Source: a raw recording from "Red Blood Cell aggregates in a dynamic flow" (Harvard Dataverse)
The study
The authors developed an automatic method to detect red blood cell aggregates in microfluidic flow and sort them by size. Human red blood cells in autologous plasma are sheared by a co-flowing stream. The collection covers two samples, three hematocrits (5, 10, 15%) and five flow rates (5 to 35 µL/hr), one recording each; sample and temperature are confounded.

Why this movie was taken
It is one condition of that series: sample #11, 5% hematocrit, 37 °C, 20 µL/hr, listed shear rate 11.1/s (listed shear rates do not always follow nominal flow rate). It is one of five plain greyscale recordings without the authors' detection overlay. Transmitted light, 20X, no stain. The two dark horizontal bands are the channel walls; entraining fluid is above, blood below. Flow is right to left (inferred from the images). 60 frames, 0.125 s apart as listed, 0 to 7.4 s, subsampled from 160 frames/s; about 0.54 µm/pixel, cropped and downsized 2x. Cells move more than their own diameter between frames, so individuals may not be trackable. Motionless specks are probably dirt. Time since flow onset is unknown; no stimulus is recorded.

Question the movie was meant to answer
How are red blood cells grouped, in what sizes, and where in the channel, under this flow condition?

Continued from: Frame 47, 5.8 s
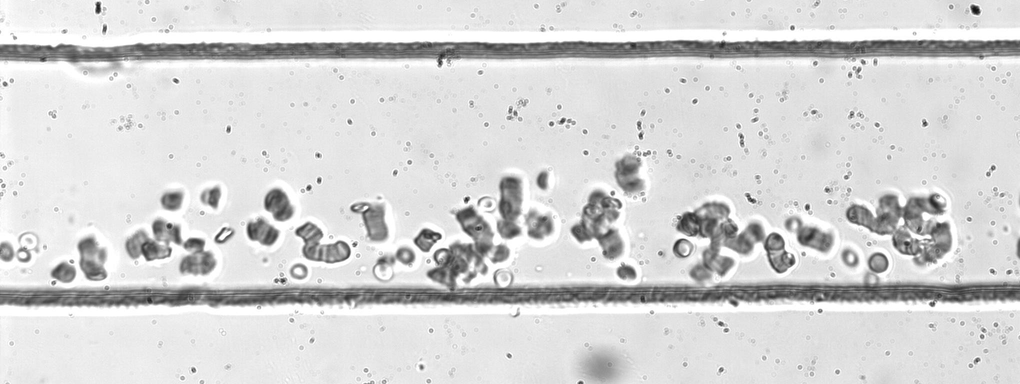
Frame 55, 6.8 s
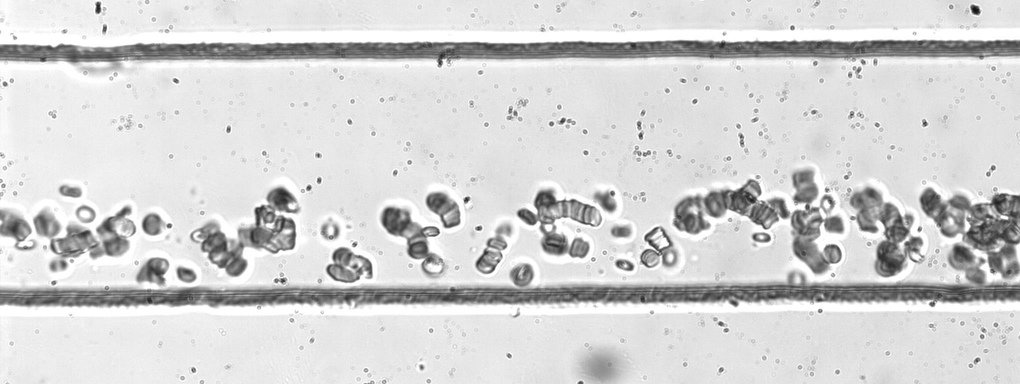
Shear is tumbling individual rouleaux without breaking their stacks, while the flow that peaked around 4 to 5 s slackens. A crisply striped rouleau, most likely the same one throughout, enters lying along the flow at 6.0 s, leans at 6.1 s, stands nearly upright by 6.3 s, tilts the other way at 6.4 s and lies along the flow again by 6.5 to 6.6 s. Its inner end tips downstream, as expected where flow is slower at the wall. Half a turn in about 0.5 s implies, for a rod of its length, a local shear somewhat above the listed 11.1/s, and its banding persists, so its face-to-face bonds hold. It slows from about 90 to 75 µm per frame as it crosses.

The small inner-edge stack passes through unattached and travels more slowly than this rouleau, despite being farther from the blood-side wall. It probably rides nearer the channel floor or ceiling.

By 6.8 s, short stacks and small clumps lead, followed by what looks like a long banded chain and by denser clumps. The chain's focused trailing stacks belonged to the branched group entering at 6.6 s, while its blurrier leading clump was then well ahead of them across plasma. They have closed up in projection, probably because the focused stacks are faster, so this is not yet evidence of growth.

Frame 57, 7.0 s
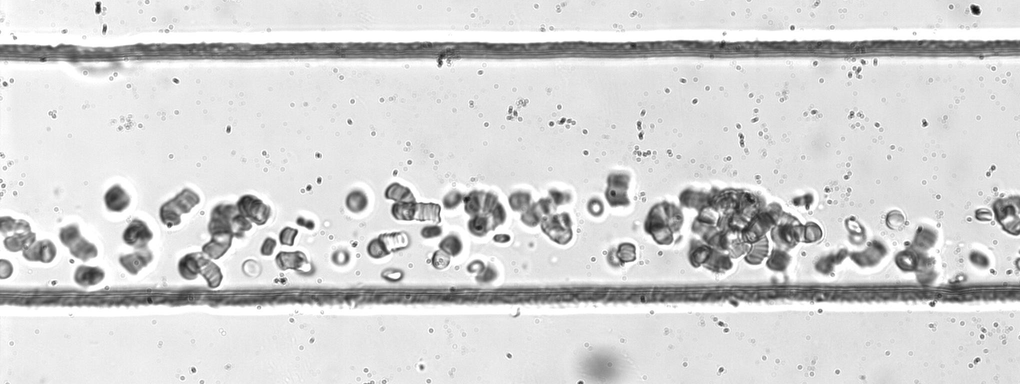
What looked like one long chain at 6.8 s is now resolved as two groups crossing in projection. A sharply focused, angled pair of stacks probably lies over its trailing end at 6.8 s, reaches its leading end by 6.9 s and is clear ahead of it by 7.0 s, still banded. It covers about 1.5 times the distance of the blurrier cells it passes, at about the same distance from the wall. Those slower cells probably ride nearer the channel floor or ceiling, so speed depends on depth as well as wall distance. They now form two clumps with a narrow plasma gap, perhaps because a weak side contact opened.

Behind, a dense, sharply banded core appears to crowd over a slower, looser group, so this mass's size also partly reflects overlap. The core stays packed around small plasma pockets, which could mean genuine bonding or stacks crossing at nearby depths. Lone discs and small wall-side clumps follow it; capture is not evident.

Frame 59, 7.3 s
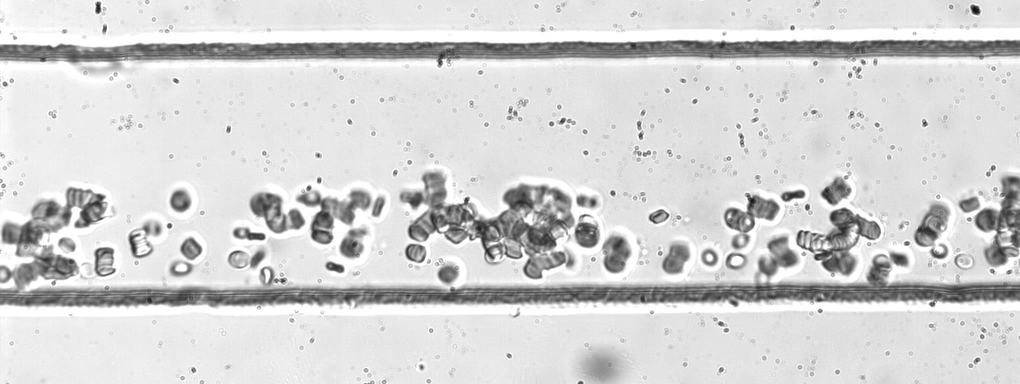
Shear is stretching and trimming the dense mass while its rouleaux bend. By 7.1 s its core has closed the plasma gap to the clump ahead. By 7.3 s the combined group has become two lobes joined by a narrow neck of cells. The neck may be side contacts under tension, or only overlap in depth.

A short stack at the mass's lower trailing edge best matches the one now left near the blood-side wall. It advanced about half as far as the mass, and a neighbouring pair even less, so it was probably overrun rather than bound. The upright inner-edge stack, slower despite its distance from the wall, now touches the leading lobe in projection.

Upstream, a long curved rouleau keeps its banding and its sagging bend, with its trailing limb curling farther toward the cell-free stream, where a short smooth stack rides at its end. Face-to-face bonds thus seem to let a stack flex without breaking.

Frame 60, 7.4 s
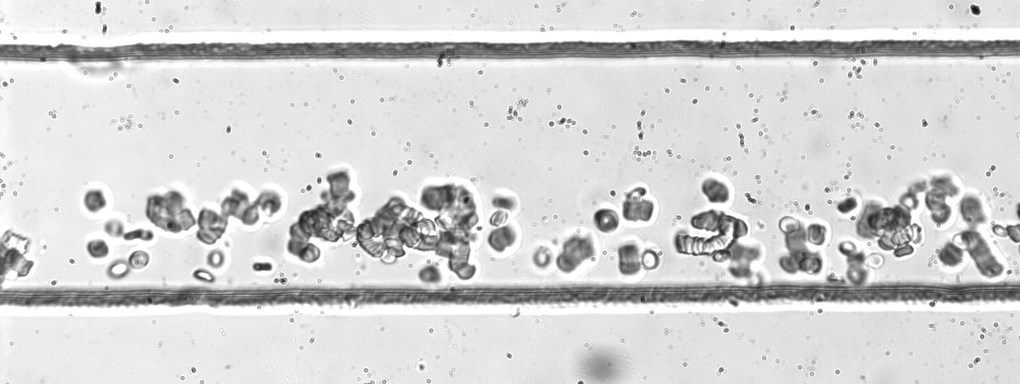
Cells at different depths and distances from the wall are now sliding apart within the dense mass. Its sharply focused core runs ahead of the blurred inner arch, which covers only about 70% of the core's distance, so the arch was probably overlapping it from nearer the channel floor or ceiling. The two-lobed size at 7.3 s was therefore partly overlap, and the neck between the lobes now looks nearly parted. The upright inner-edge stack is likewise overtaken by the leading lobe rather than captured. A banded stack at the trailing underside swings upright as its inner end tips downstream, while a lone wall-side disc, advancing about a fifth as far as the core, stays single.

Upstream, the curved rouleau now looks like a hook around a plasma pocket. Its trailing limb curls farther inward, still crisply banded, but the hook's inner limb is probably the separate smooth stack that has ridden at its trailing end since 7.1 s and has swung forward in faster fluid. Lone discs, short stacks and clumps remain on the blood side, with no net growth demonstrated.

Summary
Plasma proteins, chiefly fibrinogen, are known to hold human red cells face to face in reversible rouleaux. Here, a co-flowing stream drags the blood layer, so cells farther from the blood-side wall generally travel faster, and sharply focused cells, probably near mid-depth, outrun blurred ones at the same distance. The flow is not steady: focused inner cells move about 0.6 mm/s at 1.4 s, 1.0 mm/s at 4.0 to 4.4 s and 0.7 mm/s at 7 s, and the blood layer widens from about 48 to 59 µm and grows denser near the peak. Aggregates are already present at 0.0 s. Denser blood arrives by 2.0 s, the most crowded clumps pass at about 3.6 to 4.8 s, smaller groups by 5.8 s, and large clumps again by 7.4 s.

Faster groups repeatedly overtake slower cells, crowding together in projection and then parting, as with the mass that builds up at 4.4 to 4.5 s and sheds slower cells by 4.8 s. Side contacts thus seem weak, although many were probably only overlap at different depths. Face-to-face stacks last longer: rouleaux tumble through about half a turn at 1.0 to 1.5, 4.4 to 4.8 and 6.0 to 6.5 s with their banding intact. Lasting capture, net growth and unambiguous breakup were not shown.

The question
The movie answers partly. Most cells travel in groups, from pairs and short rouleaux to branched clumps of probably a dozen or more, alongside persistent lone discs. All sizes occur at once (0.0, 4.3, 7.4 s), and the mix varies with what arrives (3.6 versus 5.8 s). Apparent areas average roughly 280 to 550 µm², inflated by overlap (4.5, 7.0 s); published averages for this sample are 159 to 586 µm² across shear rates, with little dependence on shear at 5% hematocrit (PMC6053157). Cells occupy roughly the blood-side half of the channel, and the entraining stream stays essentially cell-free. Sorting by size across the layer is slight: small objects lie a median of about 23 µm from the wall and large clumps about 27 µm, part of which is simply that large clumps cannot centre close to it. One recording cannot show how flow rate, hematocrit or temperature changes sizes, and the single listed 11.1/s hides a changing shear.

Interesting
1. Speed rises and falls by more than half within 7.4 s while the blood layer widens and thickens, and two slower recordings of the same sample swing similarly. Blood inflow probably surges; syringe pumps are known to be unsteady at low flow (PMC7231304). Confidence is high for the change, low for the cause. Logging inlet pressure and reporting size against instantaneous shear would test it.

2. A bent rouleau about 30 µm long changes from a hook to a U to a V between 4.0 and 4.4 s, still banded. Bonded discs may slide or tilt slightly, making stacks flexible. Confidence is moderate, because other cells overlap it. Full-rate tracking with depth imaging, at varied fibrinogen, would test this.

3. A wall-side disc stays single while a clump passes over it (4.3 to 4.5 s). Contact may be too brief or at another depth, or some cells may adhere poorly. Confidence is moderate for non-capture and low for cause. Pairing fractionated cells in optical tweezers, with controlled contact times, would separate these.

